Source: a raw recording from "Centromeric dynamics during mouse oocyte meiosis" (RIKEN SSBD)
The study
Confocal time-lapses of mouse oocytes in meiosis, concerned with SUMO, PIAS ligases, Sgo2 and PP2A at centromeres, and with centromeric cohesion.

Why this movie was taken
It is one of several recordings of oocytes expressing tagged SUMO1, SUMO2 or SUMO3 in conjugatable (gg) form, apparently to follow where each SUMO is during meiosis. This oocyte expresses SUMO2gg, going by the folder name; "NG" in the file name probably means mNeonGreen. Left panel: fluorescence, a maximum projection of 10 planes 2.7 µm apart; green is tagged SUMO2, magenta is unnamed but probably H2B-mCherry (chromosomes). Right panel: transmitted light, middle plane. Scale 0.085 µm per pixel, field 30 µm. 62 frames about 10 min apart, 0 to 611.2 min; 28 are missing and black. The stage at the first frame is not recorded, and no treatment is mentioned. Whole-field jumps are probably microscope re-centring. Images are smoothed, gamma 0.8, with one fixed contrast per channel, so a weak channel can show mostly background; bleaching is uncorrected. The projection hides depth. The recording was not chosen for what it shows and may be uneventful.

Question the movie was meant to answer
Where is tagged SUMO2 in the oocyte relative to the chromosomes, and does its distribution or intensity change over time?

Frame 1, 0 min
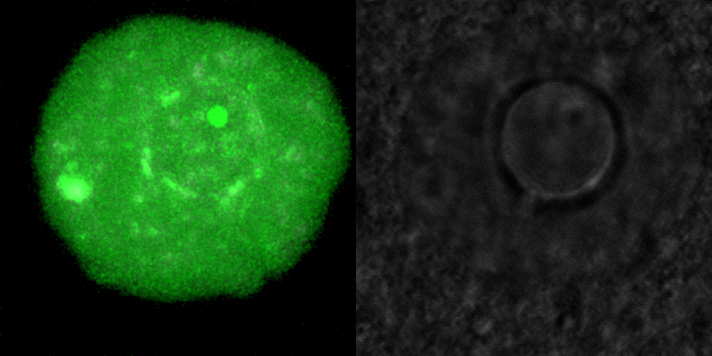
This is a fully grown mouse oocyte still arrested in prophase I, with its nucleus, the germinal vesicle, intact. The roughly 26 µm fluorescent disc is the size of that nucleus rather than of a whole oocyte (about 75-80 µm in general), and transmitted light shows a smooth nucleoplasm bordered by granular cytoplasm. The sphere inside, about 10 µm across, is the nucleolus. The chromatin marker forms a ring around it, the surrounded-nucleolus state that in mice marks oocytes competent to mature and that gathers all centromeres at the nucleolar surface (PMC11503394).

SUMO2 is a small protein that E1, E2 (Ubc9) and E3 enzymes such as PIAS attach to target proteins and SENP proteases remove. The tagged gg form can be conjugated, but its fluorescence cannot separate conjugated from free SUMO2. Here it fills the nucleus, while the cytoplasm is near background, consistent with known nuclear import and retention of SUMO machinery.

SUMO2 is further enriched in short arcs where this perinucleolar chromatin ring is densest, so probably on centromeric heterochromatin. A patch almost 3 µm wide near the nuclear edge is bright in both signals and is probably a chromocentre away from the nucleolus. A compact sphere about 1.8 µm across, also faintly visible in transmitted light over the nucleolus, is SUMO2-rich with little chromatin signal, so probably a nuclear body.

If meiosis resumes, Cdk1 should trigger envelope breakdown; the recording can test whether SUMO2 then disperses or stays on chromosomes and centromeres.

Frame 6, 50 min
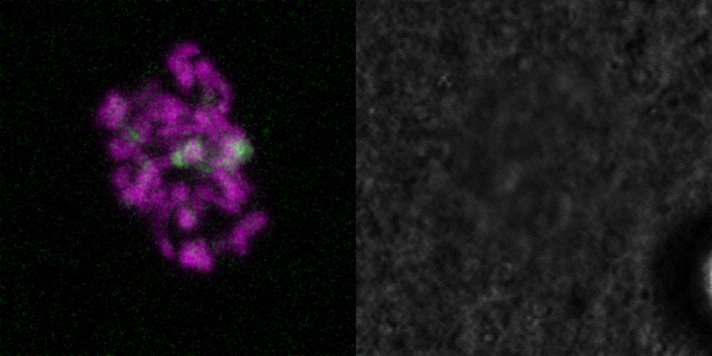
The oocyte has resumed meiosis: within these 50 minutes its nuclear envelope broke down, the nucleolus disassembled and the chromatin condensed into thick, separate-looking bodies, probably bivalents, in a loose cluster about 14 by 19 µm. This is early prometaphase I, with no metaphase plate yet. Cdk1 activation probably drove all three changes, but the frames between are missing, so their order is unseen.

The nuclear SUMO2 pool has escaped, and the compact SUMO2-rich body can no longer be recognised as a separate sphere. Spreading from a 26 µm nucleus through a whole oocyte would dilute the pool roughly 25-fold, enough to explain the near-background cytoplasm without degradation.

What remains is local: SUMO2 persists in a few patches, the strongest about 1-2 µm across, on or beside chromosomes in the middle and at one edge of the cluster, while most arms carry little. Resisting dilution suggests conjugated or tightly bound SUMO2. The patches could be pericentromeric chromatin, remnants of perinucleolar material or what is left of the compact body; without a centromere marker, this frame cannot decide.

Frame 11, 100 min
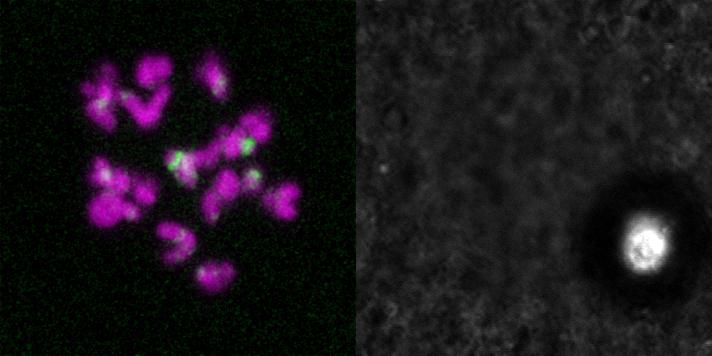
The oocyte is progressing through prometaphase I: its chromosomes keep condensing and come apart into compact bodies, several clearly V- or C-shaped as bivalents can be. The group opens gradually to about 18 by 20 µm, mostly by widening, with chromatin-free gaps and no metaphase plate. In mouse oocytes at this stage, a growing ball of microtubules and its motors push chromosomes outward and separate them. That probably happens here, though the spindle is unlabelled.

SUMO2 on the chromosomes first rises: between 50 and 70 min its total signal there almost doubles, while the chromatin marker gains only about a sixth, so focus alone is an unlikely cause. Diffuse patches become six or more bright foci, the largest about 1.3-1.4 µm across, several beside rather than on the densest chromatin. New conjugation could do this; Cdk1 stimulates the E2 enzyme Ubc9 in vitro (PMC3317942). The brightest, a round focus at the cluster edge at 60 min, may instead be a remnant of the compact nuclear body.

By 100 min the total is back near its 50 min level and only about three foci remain strong. Some sit at chromosome ends or sides. Mouse centromeres lie near chromosome ends, so this favours pericentromeric chromatin, but uneven labelling also fits material inherited from the nucleolar surface. The fall could reflect deSUMOylation, release or bleaching.

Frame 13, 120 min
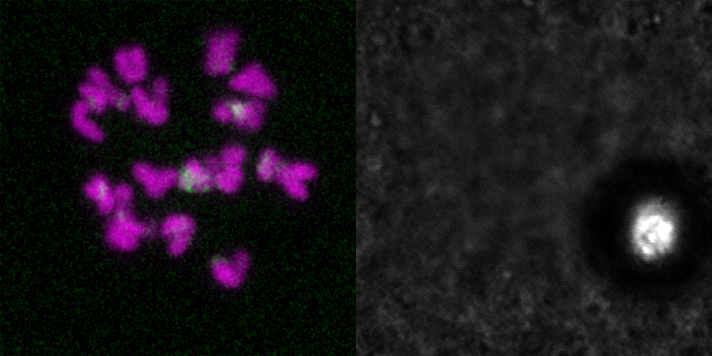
The oocyte is still in prometaphase I, and its bivalents keep moving apart: the group now spans about 21 by 22 µm, with wider chromatin-free gaps and no metaphase plate. Several bivalents show clear V, C or multi-lobed outlines. Outward pushing by a growing, unlabelled spindle could still explain the spread. Because the bivalents move and turn substantially between frames, I cannot match most of them individually.

SUMO2 keeps declining on the chromosomes. The three strong foci have given way to a patchy zone about 2-3 µm wide on one central chromosome, brightest along its edge, and a whitish spot between the lobes of another; a few others retain only a faint haze. The cytoplasm moves the other way: still dim, it is now more than twice as bright as at 50 min, so free SUMO2 may be recovering through release from chromosomes or new synthesis. Net deSUMOylation is plausible, since the SUMO2/3 protease SENP3 gathers around the chromosomes soon after envelope breakdown in mouse oocytes (PMC4616058). Bleaching may contribute, although the chromatin marker does not fade, and overlap in the projection makes placement at centromeres uncertain.

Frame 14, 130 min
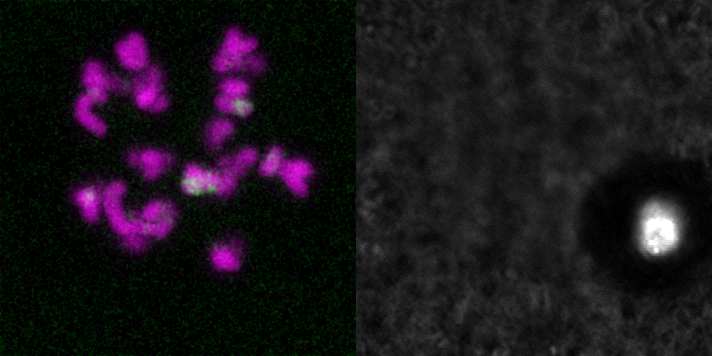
The oocyte remains in prometaphase I, but outward spreading of its bivalents has levelled off: the group still spans about 21 by 21 µm. Movement is now mainly local. The long curved bivalent at one edge barely moves, while others turn or shift by a few micrometres, as expected if unstable microtubule contacts and motors tug each one differently. No metaphase plate has formed. The wide chromatin-poor space could hold part of the unlabelled spindle, but that is a guess.

SUMO2 shows no clear further fall. The central chromosome keeps its patch along the same edge, brightest in two small spots. A neighbouring bivalent that carried SUMO2 between its lobes now has a spot on an outer lobe, perhaps because it rotated. The patches therefore appear to travel with particular chromosomes, favouring stable attachment to chromatin or its surface. Most chromosomes carry little SUMO2, so these are not equal marks at every centromere.

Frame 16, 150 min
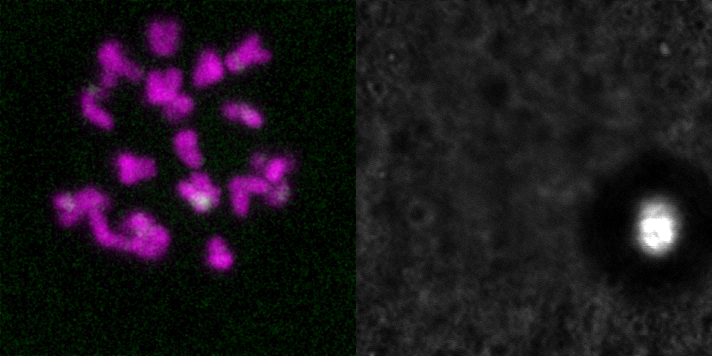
The oocyte is still in prometaphase I. Its bivalents move individually without spreading further: the group still spans about 20 by 21 µm. They look more compact and better separated, with several short rods and three-lobed bodies, as expected from continuing condensation and probably from microtubule-driven sorting. Most lie around the periphery with a few inside. In other mouse oocytes, bivalents are carried to the surface of the early spindle, so that could be happening here, but the spindle is unlabelled and the projection hides depth.

SUMO2 becomes more restricted. What is probably the same central chromosome now carries one spot about 1.5 µm across near one end instead of an elongated edge patch, and the spot on the outer neighbour is reduced to haze. Rotation could shorten the patch, but loss of conjugates or bleaching may add to it. Faint SUMO2 also marks the ends of a few other bivalents, including the curved one at the edge, modestly supporting pericentromeric placement.

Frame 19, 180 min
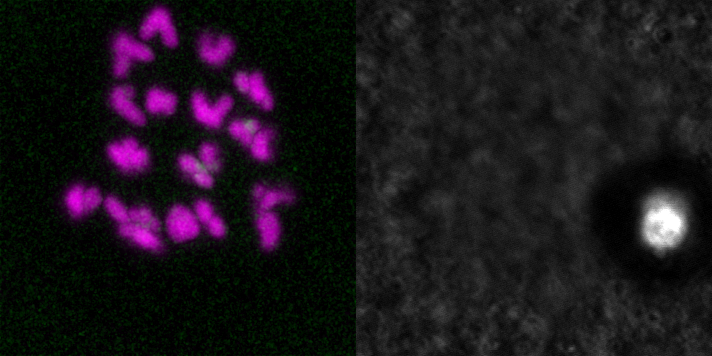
The oocyte remains in prometaphase I, with its bivalents individualised but not aligned: the group still spans about 19 by 21 µm and has no metaphase plate. Several bivalents now show open V shapes or paired lobes, as expected when condensed homologues remain joined by chiasmata. At least 15 bodies can be told apart, approaching the 20 bivalents of a mouse oocyte, with overlaps probably hiding the rest. Their rearrangement without net spreading suggests that microtubules are still turning and sorting them, although these forces are unseen.

SUMO2 falls further on its strongest chromosome. The bright spot has gone, and the central bivalent, probably the same one, carries only faint streaks and a small spot along the cleft between its lobes. Another bivalent near the edge has a separate spot about 1 µm across at one lobe's end. That spot may have turned into view rather than newly formed. Continued deSUMOylation or release fits the decline, but bleaching could contribute, and most bivalents carry little SUMO2.

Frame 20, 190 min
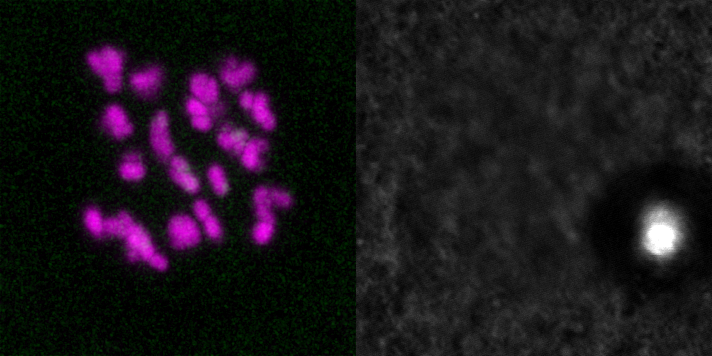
The oocyte is still in prometaphase I, but its bivalents have begun to draw together and line up. The group shrinks from about 20 by 21 to 18 by 19 µm, mainly as chromosomes on one side move inward by a few micrometres while those opposite shift less. Many bodies now look like rods sharing one direction, an order that was absent at 130 min and only slight at 180 min. Pulling on joined homologues along one spindle axis would produce this, so the unlabelled spindle is probably becoming bipolar. Tilting could explain one step of shrinkage, but not the alignment.

The central body I called one bivalent at 180 min now appears as two rods separated by a clear gap. They were probably neighbouring chromosomes overlapping in projection, although separation of homologues cannot be excluded.

SUMO2 shows no clear further fall. One rod keeps faint streaks along its length, the other has SUMO2 at one end, and the bivalent near the edge retains a weaker, more diffuse patch. End placement again fits pericentromeric chromatin, but the streaks do not fit centromeres alone.

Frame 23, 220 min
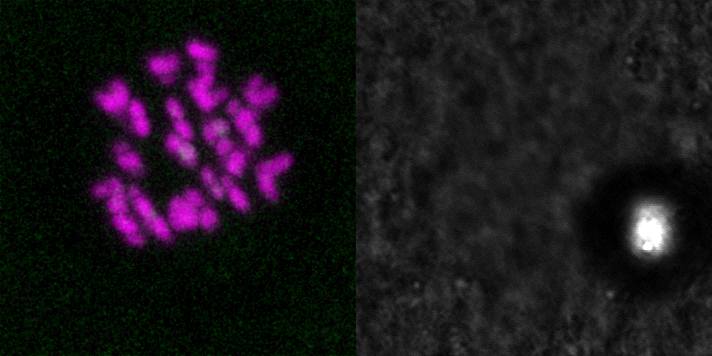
The oocyte remains in prometaphase I, and its bivalents keep the shared direction they took up by 190 min: many lie as narrow, two-lobed rods with parallel long axes. Homologous kinetochores pulled toward opposite poles while chiasmata hold the pair together would produce this, so a bipolar spindle is probably stretching them, although it is unlabelled. The group tightens slightly again, to about 17 by 18 µm, around a chromatin-free centre. No edge-on metaphase plate is visible, but the open ring would fit the prometaphase belt that bivalents form around the spindle equator in mouse oocytes (PMC12457643), seen obliquely. The two central rods each show two lobes, favouring whole bivalents over separated homologues.

SUMO2 stays low without a clear net fall. One central rod carries a spot about 1.4 µm across on one lobe, and the bivalent nearer the edge keeps its haze. Faint SUMO2 also lies midway along another rod, whereas centromeres of a stretched mouse bivalent should face outward, so not all residual SUMO2 looks centromeric.

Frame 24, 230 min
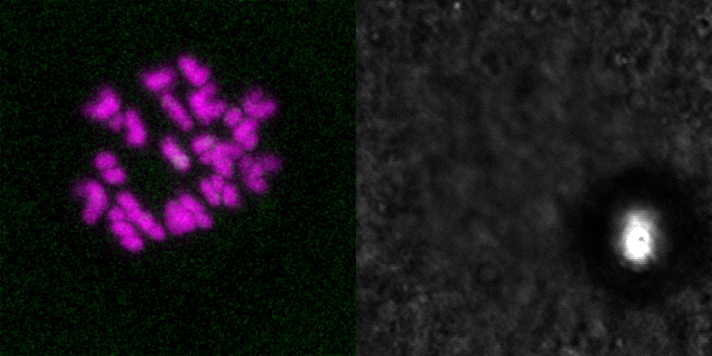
The oocyte stays in prometaphase I, and its bivalents keep their order without an edge-on plate. The group holds at about 17 by 17 µm, still around a chromatin-free centre, so gathering pauses here, and much of the apparent displacement is shared by the whole field. Many rods still lie roughly parallel, which supports sustained bipolar pulling on joined homologues, although several V-shaped or branched bodies remain differently oriented.

Rearrangement is local. The two central rods, nearly touching at 220 min, now have a clear gap of about 1.5 µm, and each keeps an elongated form, further favouring independent bivalents. A bivalent at one side now shows two distinct round lobes, through stretching or turning.

SUMO2 persists at the same end of one central rod, at similar brightness, so this is probably a stably bound, chromosome-specific pool. Its neighbour retains weaker haze, while the midway signal noted at 220 min is no longer distinct, weakening it as evidence for non-centromeric SUMO2.

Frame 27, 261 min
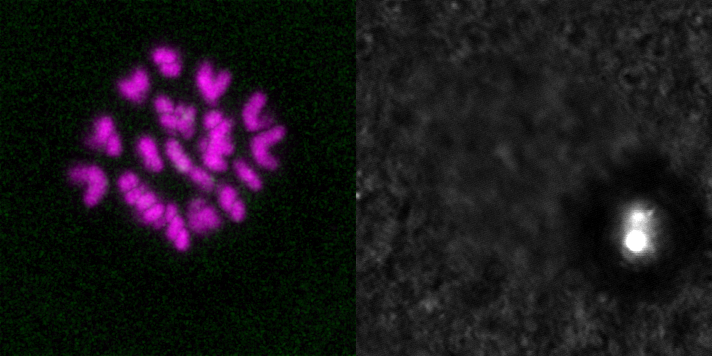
The oocyte is still in prometaphase I. Its bivalents have been reshuffled rather than drawn closer: the group is slightly larger again, about 18 by 17.5 µm. Roughly 18-20 bodies can now be distinguished, close to the expected 20 bivalents. Several at the rim are V- or C-shaped with arms opening outward, while rods occupy the middle. A belt of bivalents around the spindle, known in other mouse oocytes (PMC12457643), could look like this when viewed partly end-on. The inner rods still share nearly the direction they had at 190-230 min, so one spindle axis probably persists through the reshuffling, inclined to the image.

SUMO2 weakens and spreads out on a central rod, probably the same one as before: its end spot becomes a streak, strongest near where it now meets another rod. A pair of touching bivalents carries a faint patch on one member, possibly the earlier hazy neighbour, moved during the missing frames. Slow release, deSUMOylation or bleaching could explain the dimming; rotation could explain the shape.

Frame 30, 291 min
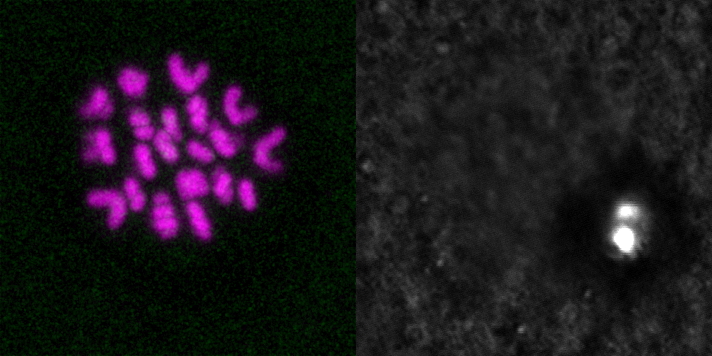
The oocyte still holds its homologues together: 20 separate bodies can now be counted, matching the 20 bivalents of a mouse oocyte and showing no sign of anaphase I. The set is slightly tighter, about 17 by 16 µm, and former clusters have resolved into single two-lobed rods, probably because microtubules shifted neighbours apart during the missing frames.

Several rim bivalents keep V or C shapes opening outward, while rods fill the interior and still share one direction. So little overlap suggests a fairly thin layer, perhaps a belt or forming plate seen obliquely from near the spindle axis.

SUMO2 is down to two weak foci on neighbouring inner rods, probably including the one that carried the streak. As these fade, a very faint, even SUMO2 signal on all bivalents has grown, to roughly twice its level at 150 min. Chromatin of equal marker brightness shows this gain, so spill-over from the chromatin marker does not explain it; low-level conjugation along arms or binding of free SUMO2 could. The cytoplasm stays dim, but clearly brighter than soon after envelope breakdown.

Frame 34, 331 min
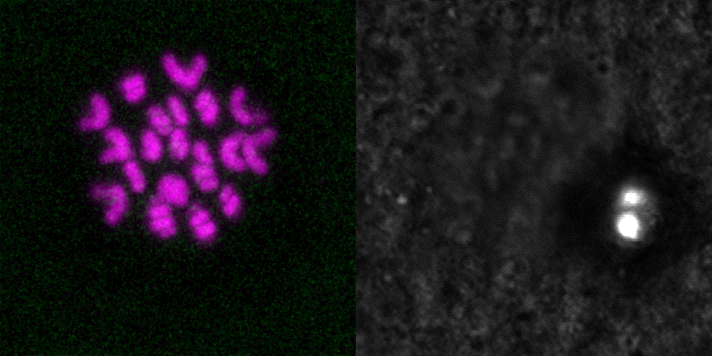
The oocyte still keeps its homologues joined and is refining a nearly settled arrangement: 20 bodies remain countable, the set still spans about 17 by 16 µm, and there is no anaphase I separation. Two bivalents, one toward each side, now look V- or C-shaped, opening outward like most others at the rim, while shorter two-lobed bodies fill the middle. This strengthens the idea of a forming plate or belt viewed from near the spindle axis, with long arms pushed outward, probably by microtubules and motors. The inner bodies still share one long axis, close to that of 291 min, so poleward pulling probably runs partly in depth and partly in the image plane. Some clefts may therefore separate homologues and others arms; the projection cannot tell. Continued cohesion along the arms would keep the pairs together.

SUMO2 loses its last clear foci: weak spots on neighbouring inner rods are still visible at 321 min and have sunk to haze by 331 min. The faint, even signal on all bivalents holds steady, and the cytoplasm stays dim without a clear change.

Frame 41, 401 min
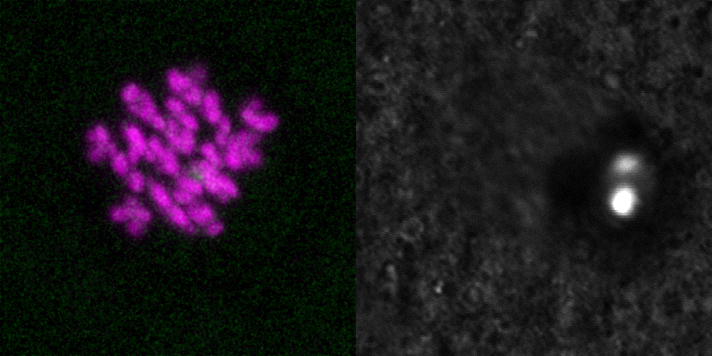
The oocyte's bivalents now form a tilted, more crowded array, with no sign of anaphase I. Through 351 min most stay separate; by 381 min many short two-lobed bodies look like long rods sharing one direction, and by 401 min they overlap more, with the group reduced to about 16 by 14 µm. Such a shared change suggests that the spindle is tilting, bringing a belt or plate previously seen nearly end-on into a more oblique view. The shared axis also turns about 20 degrees within the image, as expected if the whole spindle moves. Stronger bipolar tension may also be stretching the joined homologues; the projection cannot separate the two. The array meanwhile shifts about 2 µm relative to a refractile inclusion in the cytoplasm, which could be the first slow drift of the spindle.

SUMO2 again forms a visible patch, about 1-1.5 µm across, at the inner end of a rod where neighbours meet. Faint haze precedes it on inner bivalents, so tilting may have concentrated an existing signal in projection, although new conjugation is possible. The end position is compatible with pericentromeric chromatin, but overlap leaves its owner uncertain.

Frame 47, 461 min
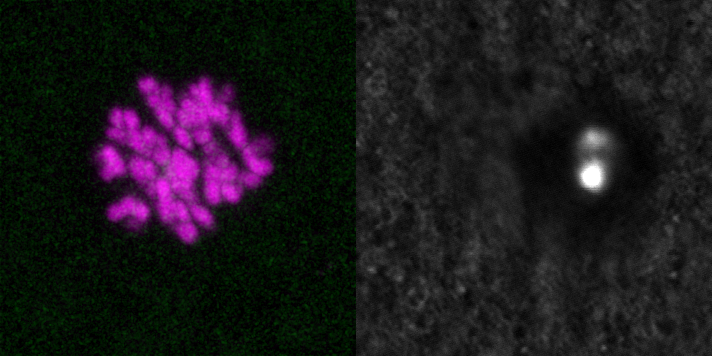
The oocyte keeps its homologues joined and its bivalents in a crowded array, with no anaphase I, and the array has begun to travel. Relative to the refractile inclusion it shifts about 3.5 µm over the hour to 461 min, faster than before, so slow spindle migration may be starting. In other mouse oocytes the spindle moves little for about six hours after envelope breakdown and then heads for the cortex (PMC6063951), which fits this timing, although the inclusion itself may also move.

The tilt I proposed at 401 min does not progress steadily. Between 411 and 431 min neighbours come apart again and a rim bivalent opens into an outward V, then by 461 min many bodies overlap once more, the group spanning about 15 by 14 µm. The rods keep nearly the same direction, so microtubules are probably shifting individual bivalents within a gently rocking spindle under bipolar tension.

SUMO2 is still held locally. Its patch is indistinct at 421 min, returns near the inner end of a long rod at 431 min, is a compact spot about 1 µm across at 451 min, and is only haze at 461 min. A bound pool carried by one moving chromosome fits better than repeated conjugation and removal, since planes 2.7 µm apart can miss so small a spot. Its position near a rod end remains compatible with pericentromeric chromatin.

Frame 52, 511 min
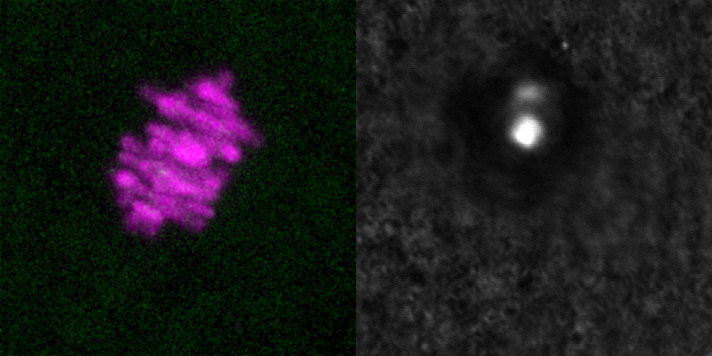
The oocyte's bivalents now read as a metaphase I plate swung toward a side view, and the whole array is migrating. Through 471 min they still form a rounded, open array, but by 501 min most lie as parallel rods, and by 511 min the set is a slanted band about 16 by 11 µm, with the rods crossing its short dimension. That is expected when homologous kinetochores are pulled to opposite poles across the plate, so the unlabelled spindle probably lies nearly in the image plane. The shared rod axis also turns about 30 degrees within the image, mostly after 471 min. Over these 50 minutes the array moves about 6.5 µm relative to the refractile inclusion, passing over it, roughly along the rods' new direction. Other mouse oocytes move the meiosis I spindle pole-first (PMC6168559), which this alignment suggests. Stronger tension probably adds to the lengthening, and some rod tips taper outward. No gap splits the band into two sets, so anaphase I is not evident.

SUMO2 stays on what is probably one inner rod: haze at 471 min, a patch at 481 min, near the rod's end at 501 min, and a small faint spot inside the band at 511 min. Other outward-facing tips lack distinct SUMO2, so a general centromeric mark remains unsupported, though overlap could hide the spot's true position.

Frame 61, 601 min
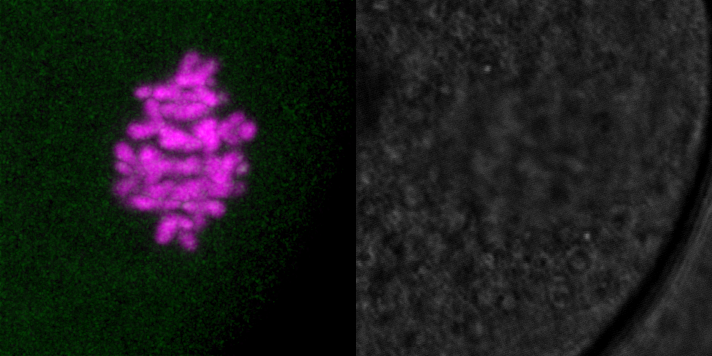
The oocyte completes its turn to an edge-on metaphase I plate and carries it to the cortex. By 571-581 min, parallel bivalents are stretched into tapered rods across the plate, as expected when homologous kinetochores are pulled apart while chiasmata hold. Between 511 and 571 min the plate moves on by about 12-13 µm relative to the refractile inclusion, faster than before and along the rods' direction, so the spindle probably travels pole-first. The oocyte edge comes to lie about 8 µm from the outermost bivalents at 601 min. Actomyosin-dependent spindle migration, known in mouse oocytes before anaphase (PMC6168559), probably explains this.

By 601 min tapered tips have become rounded, often paired knobs on both sides. Early loss of arm cohesion could do this, but so could tilt or relaxed tension; material still spans the plate, so anaphase I is unproven.

SUMO2 marks one rod's outward tip at 571 min and one tip on the same side at 601 min, favouring pericentromeric placement on that bivalent, although no tip stands out at 581 min. The cytoplasm is now plainly brighter than outside the oocyte and about 1.6 times its 511 min level, while the chromatin marker is nearly unchanged. Imaging nearer the surface is therefore unlikely to explain it all; continued synthesis of tagged SUMO2 or autofluorescence could.

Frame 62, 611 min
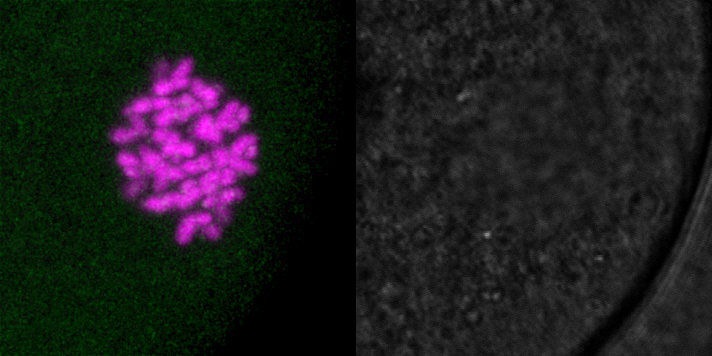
The oocyte ends the recording in metaphase I, or just before anaphase I, with its homologues not yet separated into two sets. Over these 10 minutes the plate swings about 16 degrees and becomes rounder, about 12.5 by 16 µm, and its bivalents now lie obliquely. Several rods that crossed the whole plate now look like shorter bodies with clefts between them. Renewed tilting of the spindle probably explains this shared change. Early release of arm cohesion by separase could also open clefts, but the bodies stay intermixed with no central gap. The plate comes about 1 µm nearer the cortex, its outermost bivalents now about 7 µm from the oocyte edge, so migration has slowed but may not be over.

SUMO2 shows no single dominant focus. A faint spot lies on an outward knob on the cortex-facing side, possibly the one seen at 601 min, but several spots inside the array are as bright or brighter, and tilting could have exposed or hidden any of them. Most other tips lack distinct SUMO2, so a uniform centromeric mark remains unsupported at this sensitivity. The dim cytoplasmic signal changes little.

